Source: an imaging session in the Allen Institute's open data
# One picture in eight raises most of the inhibitory cells in a patch of visual cortex

Every minute or two, the inhibitory neurons in this patch of mouse visual cortex surge together and stay high for many seconds. The surges look like waves of arousal, and some may be. Yet about half have a plainer cause: one of the eight photographs in the mouse's task has come up. While that picture is being flashed, three quarters of the cells become more active, and those near the brain's surface more than double their signal. A small, mostly deeper group falls nearly quiet.

It would be natural to call this the cells' favourite picture. But near the surface, an empty grey screen does much the same thing, to largely the same cells. The likelier reading is that seven of the pictures hold the superficial inhibitory cells down and the eighth fails to.

## The cells and the experiment

Cortical inhibitory neurons, or interneurons, inhibit one another as well as their excitatory neighbours. Other work has established the main families. Parvalbumin cells inhibit cell bodies. Somatostatin cells inhibit dendrites and other interneurons. VIP cells inhibit somatostatin cells. Layer 1, just under the surface, has its own interneurons, many marked by the gene NDNF. With such wiring, exciting one family can silence another.

In this male mouse, nearly six months old, the calcium indicator jGCaMP8s was targeted to all inhibitory families at once, with nothing to tell them apart. The recording follows 571 cell bodies in primary visual cortex, in eight stacked fields 400 µm wide and 30 to 300 µm deep, about 11 times a second. I call the 215 cells at 30 to 100 µm, roughly layer 1 and its lower border, the surface cells.

The mouse was at a late stage of training in change detection. A photograph appeared for a quarter of a second every three quarters of a second, typically for about ten seconds, and was then replaced by another. Licking after the replacement earned water. No flashes were omitted. Five minutes of grey screen came before and after the hour of the task, and a repeated film ended the session. The mouse was free to run on a disc.

Activity is given as the percentage rise in fluorescence over baseline (ΔF/F). The flash response is the quick rise after each picture appears, which began within about 50 ms and peaked near 300 ms. Sustained activity is the average over flashes and gaps together, from a picture's fifth showing onward and away from licking. The two measures tell different stories.

## One picture raises three quarters of the interneurons

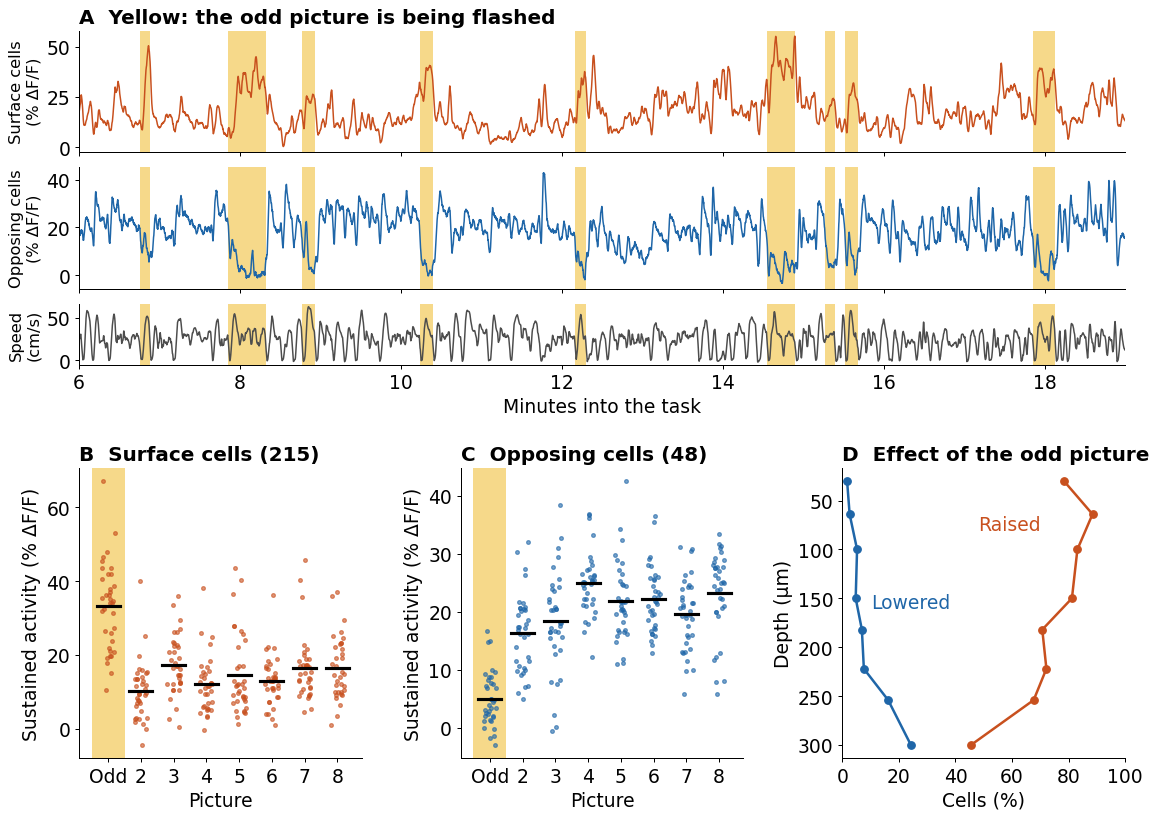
The odd picture, number 62 in the Allen collection, came up in 36 of the session's 286 runs of flashes (each run is a dot in panels B and C). During it, surface cells sustained 33% ΔF/F. During the other seven they averaged 14%, with no picture below 10% or above 17%. In 35 of its 36 appearances, the odd picture lifted them above their median for the other pictures.

In all, 423 of the 571 cells (74%) were reliably raised, after allowing for running speed and time in the session. When the picture sequence was shifted against the recording, three cells passed on average, and never more than 99. For 375 cells this picture gave the highest sustained activity of the eight, where an even split would give about 71. The effect reached 84% of the surface cells and thinned to 45% of the cells at 300 µm.

Running does not explain it. Surface cells rose from 16% to 37% when the mouse ran, and from 9% to 24% when it stood still. The effect appeared in each third of the hour, including the last, when the mouse had almost stopped working for water. Nor is it glow from the surrounding mesh of axons and dendrites, the neuropil: nine in ten raised cells stayed raised with that signal subtracted in full. The pupil was not available, so a form of arousal peculiar to this picture cannot be excluded.

Judged by flash responses alone, the same picture would rank last. Its repeated flashes evoked 2.3% across all cells, against 4.0% for the others. The picture that leaves the interneurons most active is the one whose rhythm they follow least, although an already high calcium signal may hide part of each pulse.

## A deeper minority does the opposite

Forty-eight cells (8%) were reliably lowered by the odd picture. I call them the opposing cells. They made up 3% of the surface cells and 24% of the cells at 300 µm, and their median depth was 254 µm. Their sustained activity was 16% to 25% for each of the seven ordinary pictures and 5% for the odd one. Cells picked out on half of the runs all showed the drop in the other half.

These are strongly visual neurons. An ordinary repeated flash raised them by 10%, about four times the response of surface cells. Their failure with the odd picture was immediate: its first flash evoked 5.9%, against 14.7% for the first flash of another picture. The remaining cells responded to that first flash as well as to any other (7.0% against 6.2%). The odd picture therefore does reach this patch of cortex, but either fails to excite these particular cells or recruits inhibition onto them.

The size and depth of the group are less certain than its existence. The neuropil brightens during the odd picture, and subtracting too much of it can make a cell seem to dim. Eighteen of the 48 fell reliably with no subtraction at all. In those 18 the contrast was sharper still, 32% against 7%, but the bias towards depth was weak: 3% of surface cells and 8% of those at 300 µm.

My guess is that many opposing cells are somatostatin neurons. Those are known to favour large stimuli (Bugeon and colleagues, 2022) and high contrast (Millman and colleagues, 2020). The odd picture may offer little extended contrast in the part of the visual field that this patch serves. The photographs were not available to check this.

## Near the surface, a blank screen has much the same effect

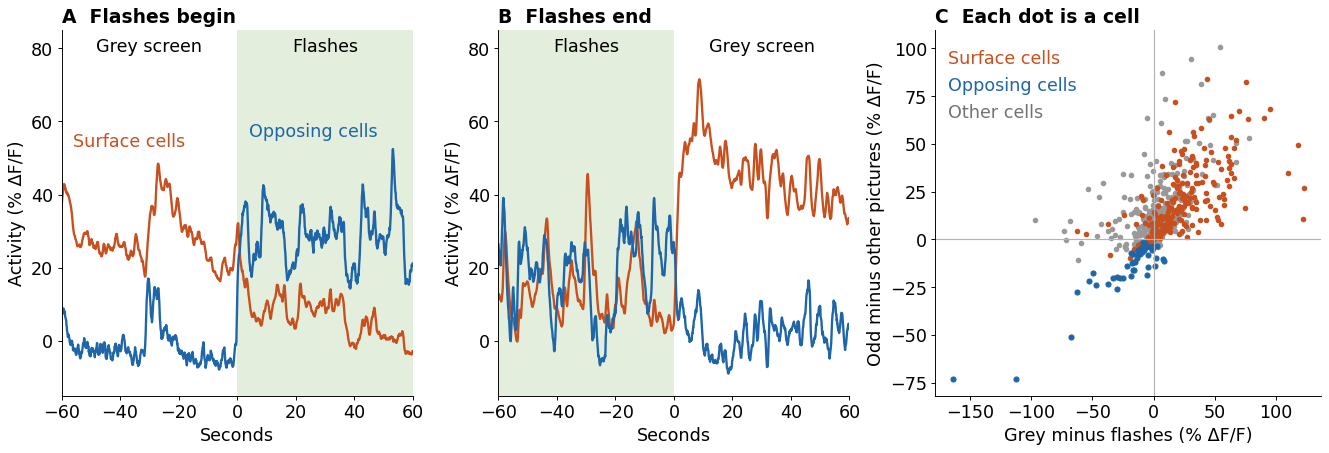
If the odd picture works by lacking something, then no picture at all should work too. It does, although here the task also starts and stops with the pictures. At matched running speeds, surface cells fell from 25% in the minutes of grey before the task to 11% once the flashes began. An hour later they rose from 15% to about 42% when the flashes ended. Opposing cells did the reverse, going from 1% to 26% at the start and from 21% to 4% at the end.

Two thirds of surface cells were more active on grey at both ends of the task, compared with a quarter of the cells at 222 µm and below. Of the 48 opposing cells, 39 were less active on grey at both ends. The final rise was quick. Surface cells began to climb within half a second of the moment the next flash was due, and were halfway up in about 0.9 s. That timing rests on a single event, two seconds after the mouse had started to run.

Cell by cell, the effect of the grey screen predicted the effect of the odd picture, with a rank correlation of 0.67 (panel C). The relation held within every depth (0.52 to 0.80). For the other pictures it ranged from −0.37 to 0.21. The match is not complete. Of the cells raised by the odd picture, grey consistently raised only half: three quarters of those at the surface, but about three in ten at 222 µm and below. The picture probably combines release with some excitation of its own.

A cell can thus seem excited by a stimulus that, on balance, suppresses it. Among surface cells, 160 rose reliably just after each flash, though in about half of them this small rise could be neuropil. Of those 160, 102 were more active at both ends of the task with nothing on the screen.

Known wiring offers a mechanism. In auditory cortex, somatostatin cells strongly inhibit layer 1 NDNF cells and receive much weaker inhibition in return (Abs and colleagues, 2018). In visual cortex, VIP cells are suppressed by familiar pictures in this same task and ramp up when a flash is omitted (Garrett and colleagues, 2020). Ordinary pictures may recruit somatostatin cells, which hold down both groups. If so, equally routine pictures can differ greatly in how much suppression they bring.

## The two groups are not a simple seesaw

Three observations limit that account. First, the groups hardly oppose each other from moment to moment. With picture and speed accounted for, their fluctuations during running were unrelated (correlation 0.06). The 18 most secure opposing cells showed only a weak negative relation (−0.20), which turned positive without neuropil subtraction. By comparison, raised cells at the surface and raised cells in the deepest three fields fluctuated closely together (0.79).

Second, the film drove both groups. During running, surface cells reached 57%, above even their 48% on the preceding grey screen, while opposing cells rose from 3% to 19%. Over the course of the film the two rose and fell together (0.67, or 0.45 with the neuropil subtracted in full). Surface cells are therefore not suppressed by visual input in general. The film's motion, its unfamiliarity or the absence of the task might make the difference.

Third, the opposing cells did not visibly lead. Their flash response shrank at once, but their sustained signal took about 1.9 s to fall halfway, while surface cells rose halfway in 0.9 s. That difference is within the uncertainty, and calcium signals fall more slowly than they rise.

Shared excitation could mask inhibition between the groups. Equally, both could be following a switch made elsewhere, among excitatory cells or in deeper layers. The recording cannot choose between these.

## The flash response adapts in one step, while the calcium level takes seconds

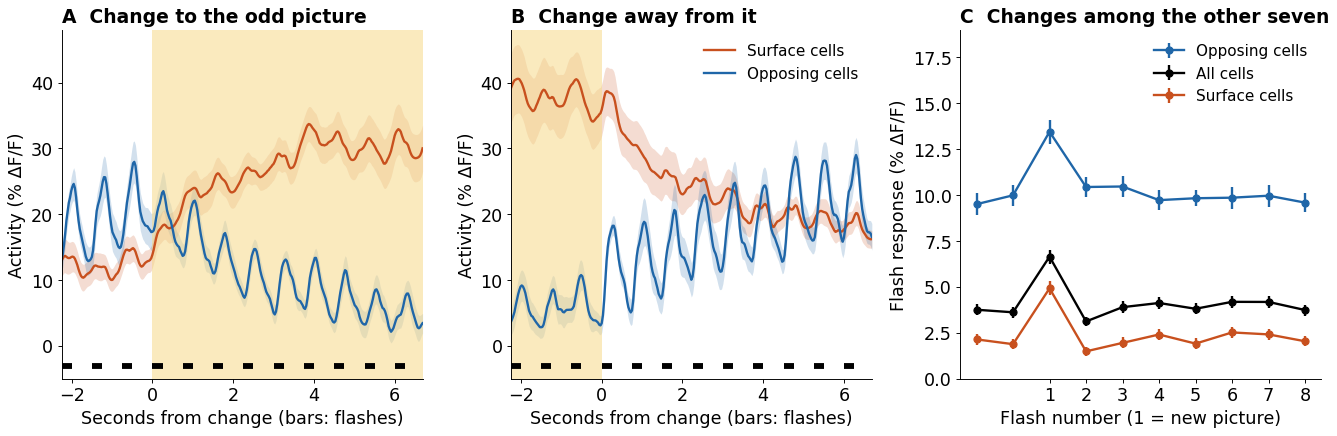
Changes that the mouse let pass without licking, mostly late in the hour, show the timing free of reward. After 19 such changes to the odd picture, the signal of surface cells climbed for about four seconds, or five to six flashes. After 16 changes away from it, the signal came halfway down in about 1.1 s and then trailed off over several more seconds. The firing itself need not be so slow. If calcium in these cells decays over 1 to 1.5 s, a step in firing at the first flash would produce much the same climb.

The flash response behaved differently (panel C). Across 101 lick-free changes among the ordinary pictures, the new picture evoked 6.6%, against 4.0% for its fifth to eighth showings. The whole decline was over by the second flash. Surface cells lost about half of their response and opposing cells about a quarter. Individually, 136 cells responded reliably more to the first flash than to the later ones, and only one did the reverse. Adaptation specific to the repeated picture, probably inherited from excitatory inputs, would produce this pattern.

Earlier history left a smaller mark. A change that ended more than 16 repeats evoked 7.7%, against 6.7% after 12 or fewer.

## Drinking quiets the network faster than stopping does

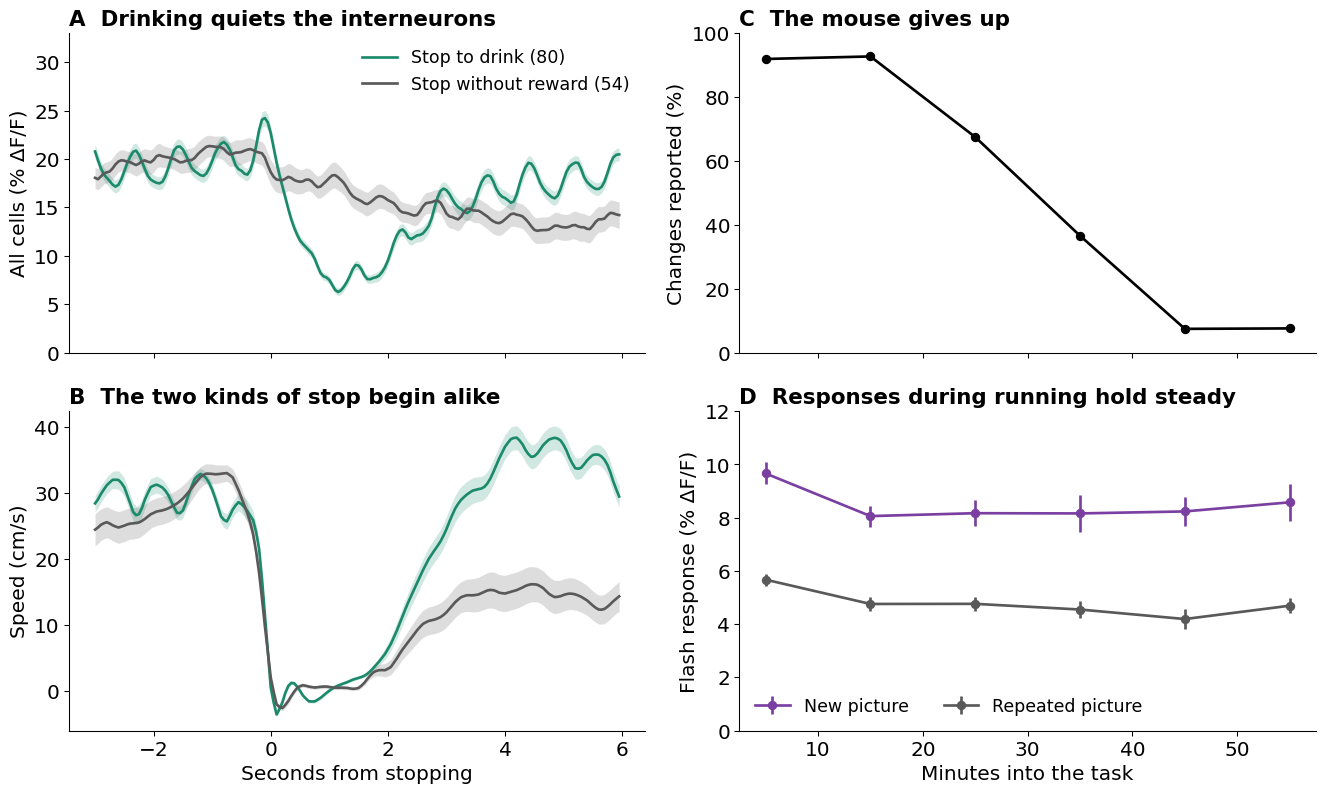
Running roughly doubled both sustained activity (from 9% to 20%) and the flash response (from 1.9% to 4.2%). This agrees with reports that locomotion recruits several interneuron families during visual stimulation (Pakan and colleagues, 2016). Less expected was how much the reason for stopping mattered.

When the mouse halted to drink, average activity dropped from 20% to 8% in about a second. When it halted from a similar speed without a reward, activity had slipped only to 17% by the same time. The comparison covers 80 rewarded and 54 unrewarded stops, none involving the odd picture. Unrewarded stops mostly came later in the session, but the difference held within the first 35 minutes (falls of about 60% and 20%).

After correct licks, 475 cells (83%) fell reliably. Only 12 rose, eight of them in the deepest field. A shift of focus during licking is an unlikely cause. Cells that were drifting into focus over the hour and cells that were drifting out should then change in opposite directions, yet at least 96% of each kind fell.

Drinking seems to bring the network quickly to its resting level and no lower. On 14 rewards earned from a standstill, activity was already low and did not fall. One possibility is that an arousing input lingers through an ordinary pause but is withdrawn when the animal starts to consume. Reward and sustained licking cannot be separated here. Reward has been reported to excite VIP cells across the cortex (Szadai and colleagues, 2022), but no widespread excitation lasted into the drinking period in this mixed population.

## The cells keep their preferences after the mouse gives up

The mouse reported 72 of 78 changes in the first 20 minutes and 8 of 108 in the last 20 (panel C above), presumably because it was no longer thirsty. Its gait changed too. Early on it braked at every flash, so that its speed swung by about 8 cm/s in time with the pictures. Late in the hour the swing was about 1 cm/s, and it ran only half of the time.

As long as the mouse ran, the interneurons' flash responses barely registered this (panel D). Among the 334 cells whose brightness stayed within twofold, a new picture evoked 8.9% during running in the first 20 minutes and 8.4% in the last 20. Repeats evoked 5.0% and 4.8%. Over the session, reported and missed changes during running evoked nearly equal responses (7.9% and 7.6%).

Each cell's pattern of sustained activity across the eight pictures was also stable. The median correlation between the first and last 20 minutes was 0.85, against 0.93 for interleaved samples and 0.27 between different cells. Of these cells, 68% kept the same best picture, mostly the odd one, where chance would give 35%. The noisier flash responses gave a correlation of 0.60, against 0.65 for interleaved samples. Without the odd picture, the correlation for sustained activity was still about 0.7. The ordinary pictures thus have stable signatures of their own. Even late in the grey gap between flashes, the population's lingering calcium signal identified the current picture more than 99% of the time in held-out runs.

None of this mapped neatly onto what the mouse reported. In the first 35 minutes it caught 15 of 19 changes to the odd picture, the same rate as for the rest (98 of 123). Its weak spot was another photograph, picture 7 in the first figure, which it caught on only 6 of 17 occasions. That picture evoked a normal response when new and the largest response of all when repeated. The average response of these cells thus explains neither the lapses nor the final loss of interest.

## How far this reaches

These are the results of one session, in one small patch of cortex in one mouse. A patch serving another part of the visual field might single out a different picture, or none. The focus drifted by 2 to 11 µm, most in the upper fields, and about two fifths of the cells changed more than twofold in brightness. The main effect survives this: the 71 surface cells that stayed steady gave the same 33% against 14%. Double counting between depths was negligible, with just one overlapping pair of cells strongly correlated.

The session shows that the sustained activity of superficial interneurons depends heavily on which picture is being repeated, and can be higher with no picture at all. That a minority of somatostatin cells sets this level is a hypothesis. It predicts that the opposing cells will prove to express somatostatin, and that silencing them will make the other seven pictures act like the odd one.

